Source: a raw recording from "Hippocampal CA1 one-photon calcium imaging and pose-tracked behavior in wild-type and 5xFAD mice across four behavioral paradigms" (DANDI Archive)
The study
The collection (201 sessions, 47 mice) was made for asking how CA1 cells represent place, movement, objects and context across days, genotypes and treatments, in three kinds of open field and a contextual fear task.

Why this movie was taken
It is one recording of many, not chosen for its content. Wild-type female mouse H14, 6 months old, no drug stated, freely explores a 44 x 44 cm arena with four fixed objects, day 1 of 4. Dorsal CA1 is filmed through a GRIN lens with a head-mounted miniscope; GCaMP6s brightens as calcium rises in active neurons. Left: fluorescence at fixed contrast. Right: local dF/F above each pixel's 30th percentile, diffuse background removed, black 0 to white +23.3%; field-wide changes show only on the left. The clip covers 59.43 s, starting 427 s into the session; 178 frames, each averaging 10 raw frames (about 0.34 s), so fast events blur. Pixels 2.12 µm. Motion-corrected by the authors; lossy compression leaves blocky texture. Scored visits: object 3 at 22.7-23.8, 26.0-30.4, 31.0-31.9 and 54.1-55.0 s; object 2 at 40.5-42.5 s; object 4 at 55.9-56.5 s. Rearing: 1.9-2.8, 3.9-5.0, 35.6-37.1 and 58.3-59.2 s. The animal is not shown.

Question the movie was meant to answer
Which parts of the CA1 field change in calcium signal during exploration, when, and do the changes coincide with movement, location, rearing or object visits?

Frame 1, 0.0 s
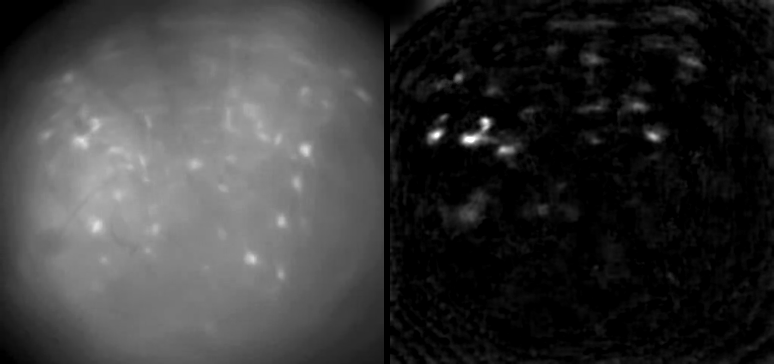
Dorsal CA1 is filmed from above, so its neurons appear as scattered small spots over a haze from out-of-focus cells and neuropil. The CAG promoter driving GCaMP6s is not cell-type specific, so most spots are probably pyramidal cells but interneurons or glia could be among them. Pyramidal cells receive CA3 and entorhinal input. When they fire, especially in bursts, voltage-gated channels and NMDA receptors admit calcium, which GCaMP6s reports with a signal that outlasts the spikes by a second or more. In other work, many CA1 cells fire only in particular places, and some are tuned to objects or behaviour; neighbouring cells share place fields no more than distant ones (PMC12933062). The recording asks whether activity here follows movement, location, rearing or object visits.

At the start, activity is sparse. A few neighbouring cells near one edge of the field, probably four or five, carry strongly raised calcium, and one cell on the opposite side is moderately active. Most of the field is near baseline. Several of the brightest cells in raw fluorescence show almost no dF/F, so their brightness probably reflects indicator level or steady resting signal rather than current firing. The broad, dim patches are probably deeper cells or neuropil. The active group may share input or overlap by chance, and its onset precedes the clip or falls within this frame. No rear or object visit is scored now.

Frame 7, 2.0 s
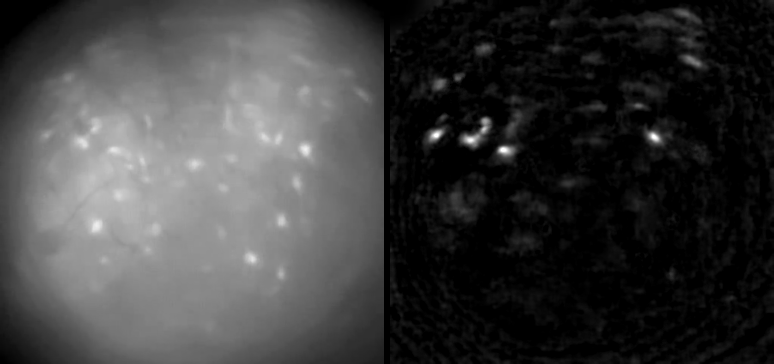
The active cells now take separate courses instead of rising and falling as a unit. In the cluster near one edge, the brightest central cell loses part of its signal over these two seconds, as expected when firing slows and calcium is pumped out and buffered. A second central cell dips until about 1.3 s and has turned upward again by 2.0 s. Their neighbour on the inner side brightens within the first half second and stays high, so it probably kept firing. The lone cell on the opposite side climbs from about 1.0 s, while a weaker source above it fades. This staggered timing argues against one shared burst and fits cells with different inputs. The animal runs by the wall until 1.4 s and is then in a corner; such coarse zones cannot test spatial tuning.

Raw fluorescence also rises broadly, by about a tenth, including in the haze between cells. That could be neuropil calcium during arousal or movement, but blood-volume or focus changes remain possible. Rearing starts only at 1.9 s, so the opposite cell's rise began before it, and the current frame is too early to show a rearing response.

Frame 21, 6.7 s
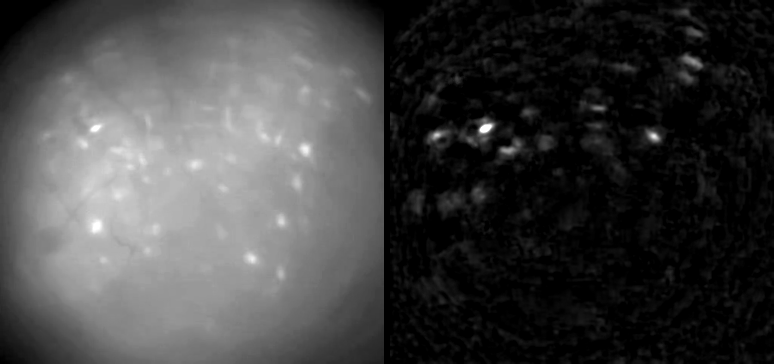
Activity within the cluster passes largely to one cell. Between 2.7 and 3.7 s this neuron brightens sharply, in raw fluorescence as well, and it stays bright to 6.7 s while its central companions weaken. GCaMP6s decay from a single burst should show by then, so repeated firing probably keeps its calcium high. The inner neighbour, high until 2.7 s, then dims and its signal spreads into an adjoining source, perhaps an overlapping cell or process. The opposite cell, slightly down by 3.4 s, surges again to its own peak at about 4.0-4.4 s and then declines, so it probably fired a second burst.

Other sources are briefer. A small cell outside the cluster switches on at about 2.4 s, during the first rear, peaks near 3.0 s and fades. A diffuse patch beside the cluster peaks at 3.4 s, and a mid-field source at about 5.0 s. These and the opposite cell's second rise are all under way by 3.7 s, just before the second rear (3.9-5.0 s), and the dominant cell outlasts that rear, so it did not start them. The animal is in a corner for most of this time, so place is as plausible as rearing; movement or a slight focus shift could contribute. The haze brightens again by 6.7 s, without a scored rear.

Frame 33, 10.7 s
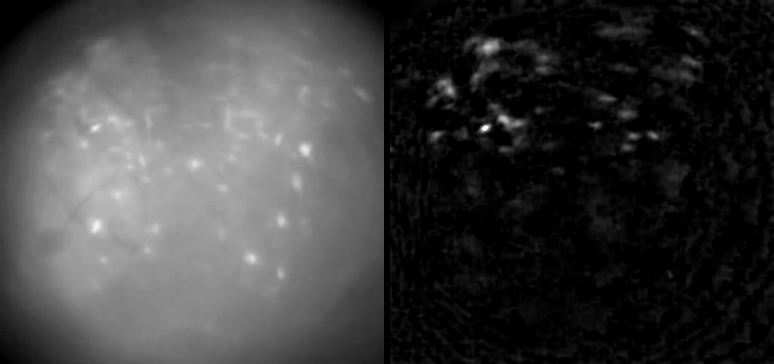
The dominant neuron in the cluster keeps its calcium high until about 8.7 s, some six seconds after its sharp rise, so it probably kept firing. Its raw fluorescence then falls by over a third by 10.7 s, so firing has clearly slowed; dF/F shows only a slight contraction because it sits at the top of its scale. The opposite cell declines throughout, while a mid-field source rises at about 7 s, peaks at 7.4-8.4 s and then fades. These separate courses again argue against one shared drive.

A different kind of signal appears around 9.1-9.4 s. Irregular patches brighten beside the dominant cell and near the cluster's outer edge, then farther out by 10.1-10.7 s. Raw fluorescence shows matching branched shapes, larger and less compact than the active somata. The outer-edge patch jumps within one frame, about a third of a second, which suits spiking neurons, seen defocused or through their dendrites, better than slow astrocyte calcium. A focus shift could also reveal them, since the haze dims and some vessel outlines change sharpness by 10.7 s. No rear or object visit is scored here, so neither explains the change; the animal stays by the wall throughout.

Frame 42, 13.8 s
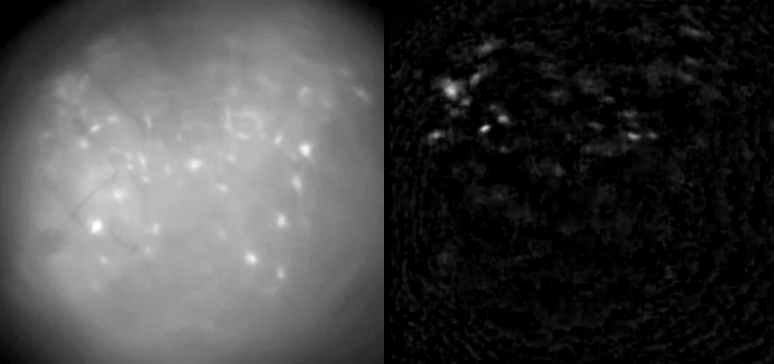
Two compact sources between the irregular patches switch on together by 11.4 s. The outer one is the brighter, and both fade over the next two seconds or so. This fast rise and slow decay fits brief bursts in two neurons, with calcium then cleared and GCaMP6s slowly releasing it; shared input or a bright process linking them is possible. The dominant neuron, active for about ten seconds, slowly dims but remains raised, so its firing has probably slowed.

As these decline, a rounder, broader source brightens by 13.4 s within the patch at the cluster's outer edge and stays high at 13.8 s. It is also visible in raw fluorescence and is probably a slightly defocused soma starting to fire.

The outermost patch and many elongated sources across the field weaken together while the haze brightens. That shared fade strengthens the case that focus or background changes contributed to the earlier patches. No rear or object visit is scored, so neither explains the new transients.

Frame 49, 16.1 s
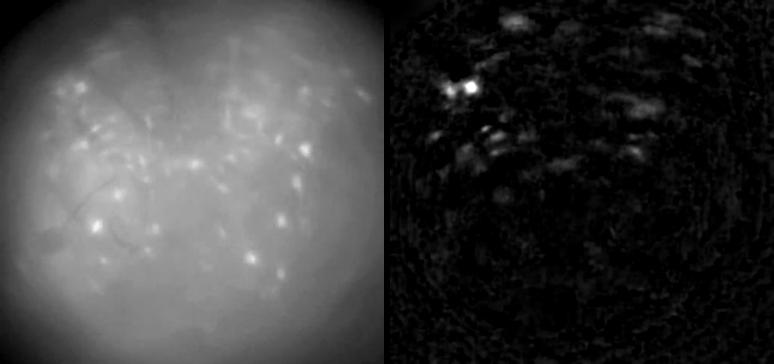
A second neuron fires hard just inside the round source that had started earlier at the cluster's outer edge. Its calcium begins rising at 14.1-14.4 s, climbs steeply by 14.8 s and stays high through 16.1 s, with a new compact spot in raw fluorescence. dF/F reaches the top of its scale, but the raw spot peaks at about 15.1 s and has eased by about a sixth at 16.1 s. This suits a strong burst followed by weaker spiking and slow GCaMP6s decay. The earlier source is dimmer than the newcomer but does not fade: it brightens a little to about 15.4 s and holds, making these probably two neighbouring somata with overlapping light.

The long-active dominant neuron shrinks further, as calcium clears. Two weaker sources beside it rise by 14.8-15.4 s and persist, while a small mid-field source lasts under a second or so.

Diffuse patches also rise near the field edge and as a band on the opposite side. The haze brightens to about 14.4 s and then dims, so neuropil calcium and focus change are hard to separate. No rear or object visit is scored. The animal left the centre for the wall at 13.5 s, about a second before the burst, so place or locomotion remain possible drivers.

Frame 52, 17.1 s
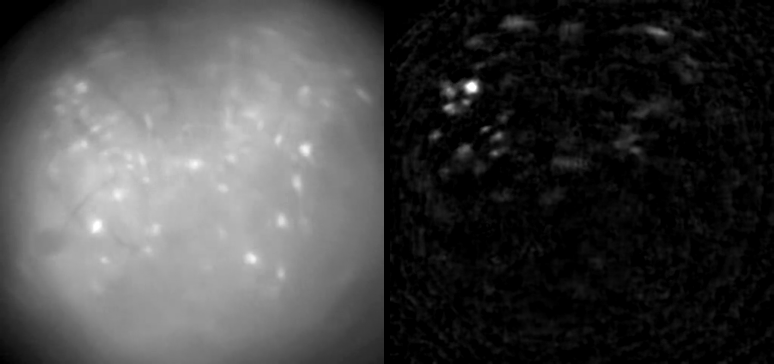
Two more sources switch on beside the strongly firing neuron, so activity at the cluster's outer edge now spreads over at least four adjacent spots. The larger newcomer is faint at 16.5 s and clear by 16.8 s; a smaller one, between it and the bright neuron, stands out by 17.1 s. Both match small spots in raw fluorescence, so they are probably somata beginning to spike, though a dendrite or a slight focus change could contribute. The bright neuron stays near the top of the scale about two seconds after its steep rise, while the earlier round source keeps fading. The staggered onsets suggest partly shared input, perhaps at one location, rather than one synchronous burst.

On the opposite side, the diffuse band weakens. Haze brightens again across the field, and many steady cells brighten with it yet show no local dF/F, as expected from shared neuropil or blood-volume change rather than their own firing. No rear or object visit is scored.

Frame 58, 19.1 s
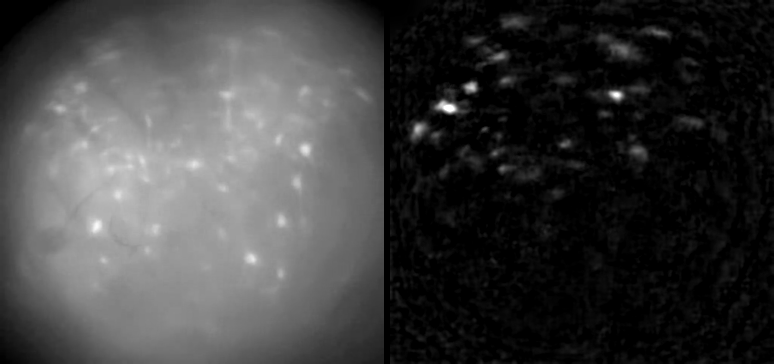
Peak activity at the cluster's outer edge passes to the larger newcomer. Its calcium climbs steeply by 17.8 s and stays near the top of the scale through 19.1 s, with a matching raw spot, confirming it as a probable soma in a strong burst. The previously dominant neighbour dims steadily from about 17.5 s, as expected when firing slows and calcium is cleared. This handover suits cells with offset drive. Adjacent place fields crossed in turn are possible, but in other work neighbouring CA1 cells do not tend to have similar fields (PMC12933062), and the animal is known only to be by the wall.

Recruitment also spreads. A source farther out appears at 18.1-18.5 s and strengthens, while a cell across the field switches on abruptly at 18.8 s and is brighter at 19.1 s, with a new compact raw spot on a faint linear structure, possibly a process.

Elongated and diffuse sources rise more weakly as the haze dims and vessels sharpen, so focus or background change may contribute to them. The compact onsets fit firing better. No rear or object visit is scored; object 3 comes over three seconds later.

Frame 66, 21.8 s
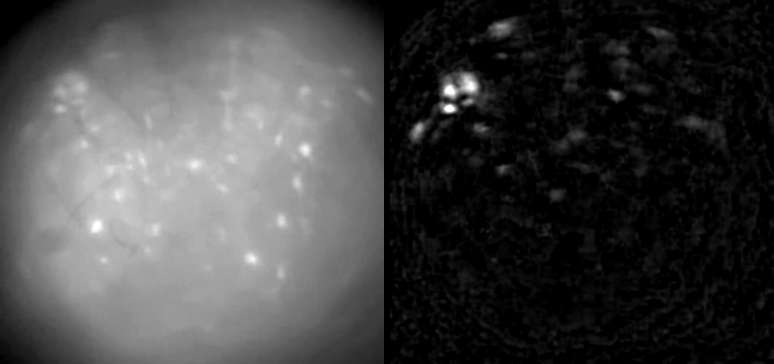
A sudden, strong calcium rise takes over the cluster's outer edge. Between 20.8 and 21.5 s, several broad lobes brighten together beside the still-active larger newcomer, and they are brighter still at 21.8 s. Raw fluorescence shows a matching rosette of rounded profiles with dark gaps, so this is a large signal and not a dF/F artefact. The two main lobes sit on the same spots, within a few micrometres, as the two neighbours that fired in turn at 13-17 s. The surge is therefore best read as those two neurons firing again, now almost together, with further light from cells or processes around them. One out-of-focus neuron split by overlying vessels is less likely, because the spots were active separately before.

The newcomer stays near the top of the scale for about four seconds, so it probably keeps firing, and the source farther out also persists. The cell across the field fades gradually after 19.5 s, consistent with a short burst and calcium clearance.

The animal leaves the wall for the centre at 20.5 s, about half a second before the surge, which begins over a second before the scored object 3 visit. Contact therefore cannot have triggered it; location or approach could have.

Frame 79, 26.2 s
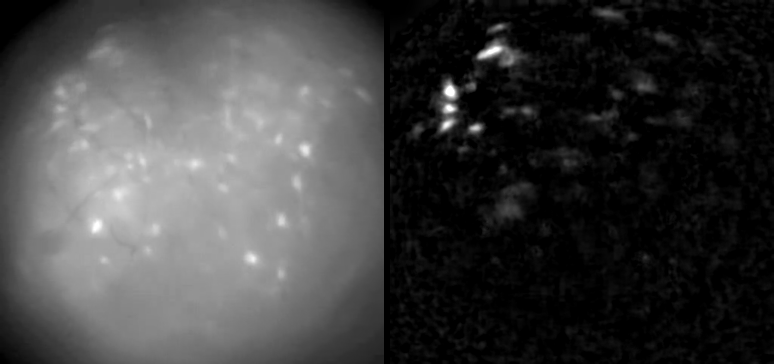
The rosette now splits into sources with separate courses. Its inner lobe fades from about 23.2 s and is weak by 25.5 s, as expected when firing slows and calcium is cleared, while the outer lobe stays near the top of the scale. That divergence again favours separate neurons. The larger newcomer beside them fades to less than half by 23.5 s and then brightens again at 23.8-24.2 s, so it probably fires a new burst.

Another source beyond the newcomer, faint at 22.5 s, brightens by 23.2 s and stays high to 26.2 s, and a cell inward of it rises from 21.8 s and again from 25.9 s, while the outermost source weakens. The first rise falls near the start of the object 3 visit (22.7-23.8 s), but it outlasts the visit by over two seconds, and the animal remains in the centre throughout, so firing tied to that location is as plausible as object contact.

By 25.5 s an elongated source, with a diffuse neighbour, brightens strongly near the field edge and in raw fluorescence, before the next visit at 26.0 s. It is probably a soma stretched by the lens, since off-axis sources across this field are drawn out around the lens axis. A broad mid-field patch grows from 24.2 s; because the haze dims as it strengthens, focus change or deeper neuropil could contribute.

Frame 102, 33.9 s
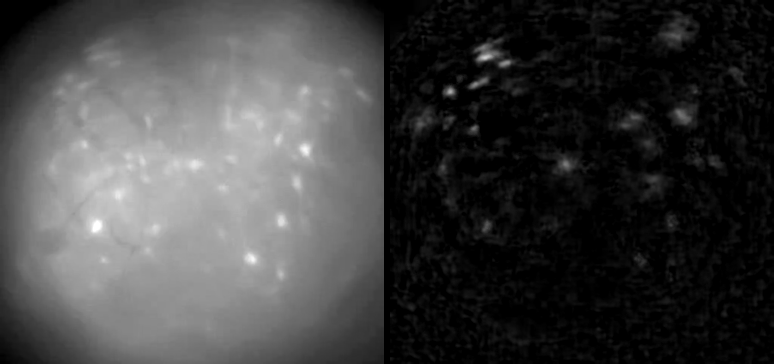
Activity spreads well beyond the cluster during the long object 3 visit (26.0-30.4 s), then contracts. Between 27.2 and 29.2 s, several sources around the outer-edge group and toward mid-field switch on one after another, and the regional haze swells in raw fluorescence, peaking at 28.5-28.9 s. Shared input at this place or during investigation could recruit several neurons and their neuropil. Many of these sources are parallel streaks, probably somata stretched by the off-axis lens, so a change in focus could have sharpened some; sideways tissue shift is too small to explain them.

The neurons already active at the outer edge weaken while the visit continues, the newcomer from about 26.5 s and the outer lobe from about 28.2 s, so object contact does not sustain their firing. The inner cell beside them peaks at 27.2 s, drops by almost half by 29.6 s and rises again to 31.6 s, spanning the animal's move from centre to wall (29.2 s) and the start of the second visit (31.0-31.9 s). Most recruited sources are fading by 32.6-33.9 s, after that visit.

Across the field, a broad edge patch builds to 30.6 s and then dims. By 33.9 s, a new mid-field source and two broader opposite-side sources appear with matching raw brightening, probably neurons beginning to fire after the animal leaves the object.

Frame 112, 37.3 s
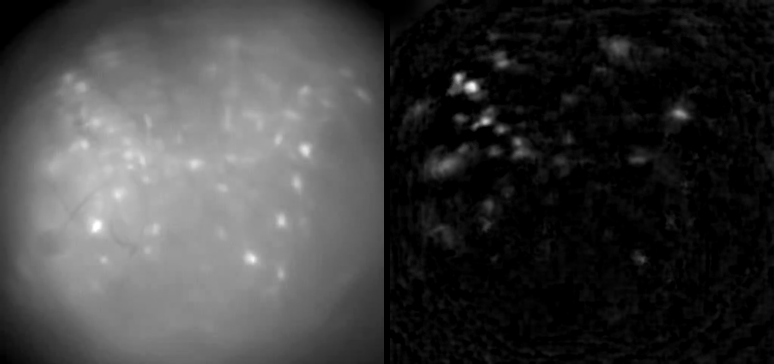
A small group of neighbouring neurons near the edge takes over as the most active, then weaker activity spreads inward from it. The inner one, the same spot that fired at about 15 and 22 s, strengthens abruptly at 34.6 s beside an already active neighbour and is at the top of the scale from 35.9 to 36.9 s before easing. Its sustained rise, with a matching raw spot, fits repeated firing. It begins about a second before the rear (35.6-37.1 s), as the animal reaches a corner (35.0 s), so rearing did not start it; place or preparatory movement could have. A third cell climbs steeply at 35.3-35.9 s, close to the start of the rear. The same cell switched on during the first rear, also in a corner, but not anew at the second, so corner or rearing could drive it.

During the rear, a broad lateral patch brightens by 36.3 s, probably deeper cells or neuropil, and a chain of small sources emerges toward mid-field, clearest at 37.3 s. Shared input during rearing could recruit them. However, stretched streaks become rounder spots and the haze dims, so a focus shift probably exposes some of this chain.

The mid-field source fades, as expected when firing stops. The opposite-side cell climbs to a peak at about 35.9 s and then eases through the rear; its rise began before it.

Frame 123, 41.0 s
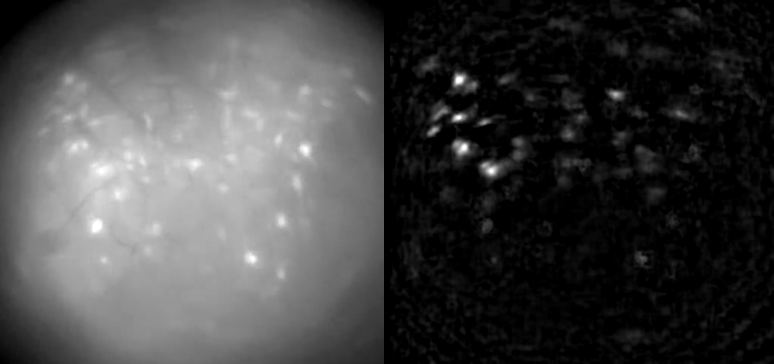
Firing shifts to new neurons between the end of the rear and the object 2 visit (40.5-42.5 s). In the edge group, the previously strongest inner cell dims while its outer neighbour stays active and is brightest by 41.0 s, so the two probably have separate drive. Inward of them, a rounded source that was weakly raised climbs steeply from 39.3 s, and a second appears at the same time and lags it by about half a second. Both match raw brightening, and this climb over more than a second fits repeated spiking that adds calcium faster than it is cleared. It begins over a second before the scored visit, while the animal is still in a corner, so contact did not start it; approach or place could have.

A cell toward the opposite side, the same one that fired at about 19 s, switches on at 38.3-38.6 s, stays high to about 39.6 s and then declines, as after a short burst. The broad lateral patch and the chain seen during the rear weaken. Narrow streaks near the edge become clearer. One of them, between the edge group and the rounded sources, rises about as strongly as they do from 39.3 s, with a matching raw streak, so it is probably another active neuron stretched by the lens.

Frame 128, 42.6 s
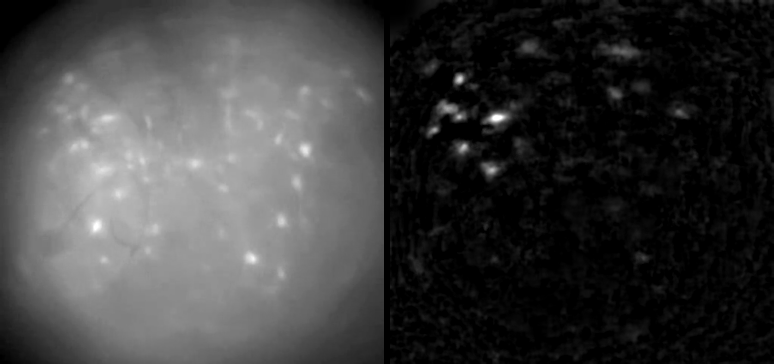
One neuron begins firing strongly during the object 2 visit while the cells active during the approach quieten. Just inward of the edge group, an elongated source that was only a faint streak strengthens from 41.3-41.6 s and climbs to the top of the scale by 42.6 s, with a matching raw streak. This steady one-second rise fits repeated spiking in a soma, probably stretched by the off-axis lens, or in a thick dendrite. Its onset, about a second into the visit (40.5-42.5 s), is compatible with an object response, but the animal also crosses from the wall into the centre at 40.9 s, so place or a change in movement fits equally well, and one visit cannot separate them.

The two rounded neurons below it fade gradually from about 41.3 s, as does the compact edge cell, so object contact does not sustain their calcium. Weak mid-field sources mostly disappear as the haze dims, while broad patches appear near the field margin, from 41.6 s and then 42.3 s. These are probably deeper cells or neuropil, though a focus shift could contribute.

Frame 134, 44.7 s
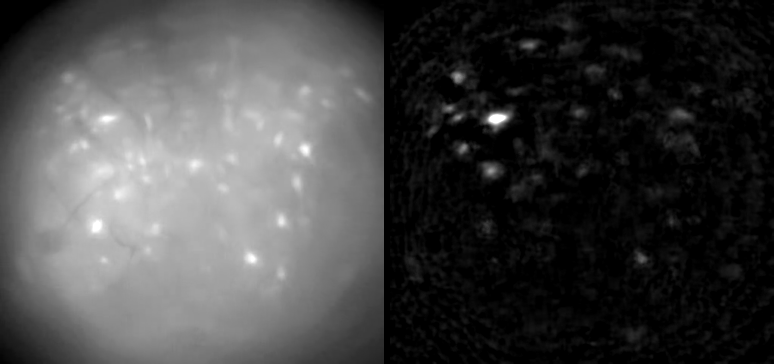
The elongated neuron that began firing late in the object 2 visit keeps firing after the animal leaves. Its calcium signal grows until about 44.0 s, then holds at the top of the scale to 44.7 s, over two seconds after the visit ended (42.5 s), with its raw streak still bright. Slow GCaMP6s decay could prolong the signal but not enlarge it, so spiking probably continued past contact. Place or the movement away from the object therefore explains it at least as well as contact does.

Around it, the sources nearer the edge fade steadily, and so does the upper rounded neuron. The lower rounded one holds its signal better, so these two also have partly separate drive.

From 43.3-43.6 s, faint irregular patches build inward of this group, are clearest around 44.0-44.3 s and then ease, while a broad opposite-side signal also rises. The haze brightens over the same period, so neuropil input is plausible, but focus or blood-volume change could contribute.

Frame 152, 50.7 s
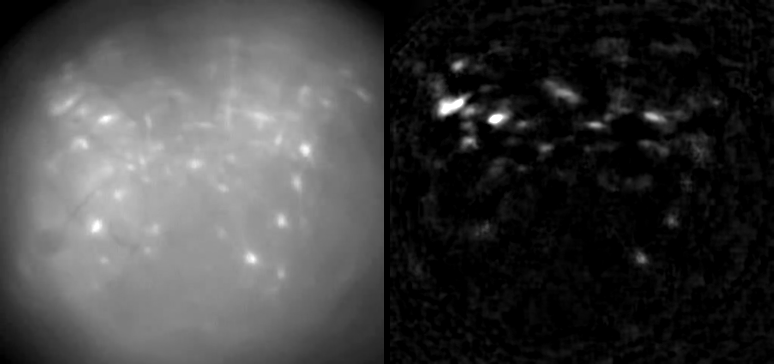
The elongated neuron keeps its calcium at the top of the dF/F scale for about eight seconds after the object 2 visit. Its raw fluorescence peaks at about 46 s and is down by only about an eighth at 50.7 s. That is far longer than GCaMP6s decay from one burst, so repeated spiking probably continued. This further weakens object contact as its sustaining drive. The animal moved from centre to wall at 44.3 s without interrupting it, so a place spanning both zones or a behavioural state fits better.

A neighbour nearer the edge joins it from about 45.7 s, sags at 47-48 s and brightens more strongly from 48.7 s, while the lower rounded neuron fades. An opposite-side source also builds slowly, so recruitment is selective and not confined to neighbours. No rear or visit is scored, and the next object 3 visit is over three seconds away.

From about 49.7 s the edge neighbour broadens as an adjoining source climbs to the top of the scale within a second, with a large stretched raw profile. It lies on the spot of the newcomer that fired at 17-27 s, so that neuron has probably become active again. Mid-field streaks appear at the same time as the haze dims, so a focus shift may contribute to those.

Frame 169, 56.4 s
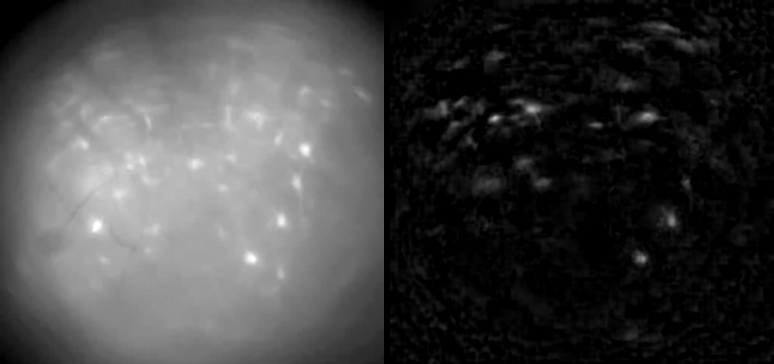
The neurons that were firing hardest go quiet, and a different, weaker set replaces them. The elongated neuron's raw fluorescence starts falling at about 51.4-51.7 s, although dF/F stays near the top of its scale to 52.7 s, and it has lost about half by 53.7 s. Its broad edge neighbour declines from about 52 s. Both keep fading through the object 3 visit (54.1-55.0 s), over seconds, as expected when spiking slows and calcium is cleared. The decline began more than two seconds before contact and shortly before the animal left the wall at 52.4 s, so contact did not start it; a change in movement or leaving a preferred place could have. The tilted mid-field source also fades by 53.7 s, which hints at a shared change in drive or focus.

A source just inward of the elongated neuron starts rising at 54.4 s, during that visit, peaks at 55.4 s and persists through object 4 (55.9-56.5 s), with two weaker ones farther inward. It may be a neuron responding at object 3 or to the place, but the much longer object 3 visit earlier raised this spot only faintly. None of the new sources matches the earlier bursts in strength, and the haze brightens and vessels sharpen by 56.4 s, so neuropil or focus change may contribute, including to the slow rise in two steady opposite-side cells.

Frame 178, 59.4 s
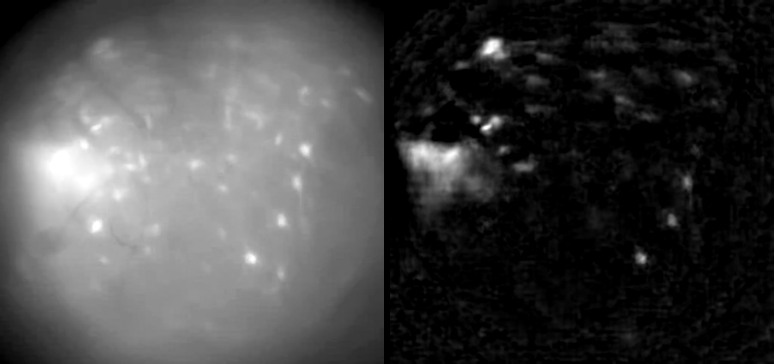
A large calcium rise erupts at the field edge beside the cluster as the clip ends. It is faint at 58.4 s, strong by 59.1 s and much larger by 59.4 s, extending inward and away from the cluster. Raw fluorescence brightens massively over some 200 µm, far larger than one in-focus soma. Probably many neurons and their neuropil are driven together, or strongly active cells lie out of focus. In other work, virally expressed GCaMP can cause local calcium waves in CA1, 200-300 µm across but advancing at only 5-25 µm/s (PMC11265795). The size fits, yet this area grows more than fourfold in a third of a second, brightening almost in place, and the clip ends too soon to show whether it travels. Its straight upper border is present in raw fluorescence too, so motion correction or compression may have shaped it, but not background removal.

More compact sources also activate: one farther along the edge is clear by 58.4 s and strong by 58.8 s, and a tight trio in the cluster sharpens by 59.1 s, one of them at the spot of the neuron that dominated early on. Both the large rise and the edge source overlap the rear (58.3-59.2 s), and the animal also reached the wall at 58.1 s, but the large one keeps growing after the rear. Earlier rears showed nothing comparable, so rearing alone is not sufficient. Among the steady opposite-side cells, one about doubles its small dF/F between 56.8 and 58.1 s and two change little.

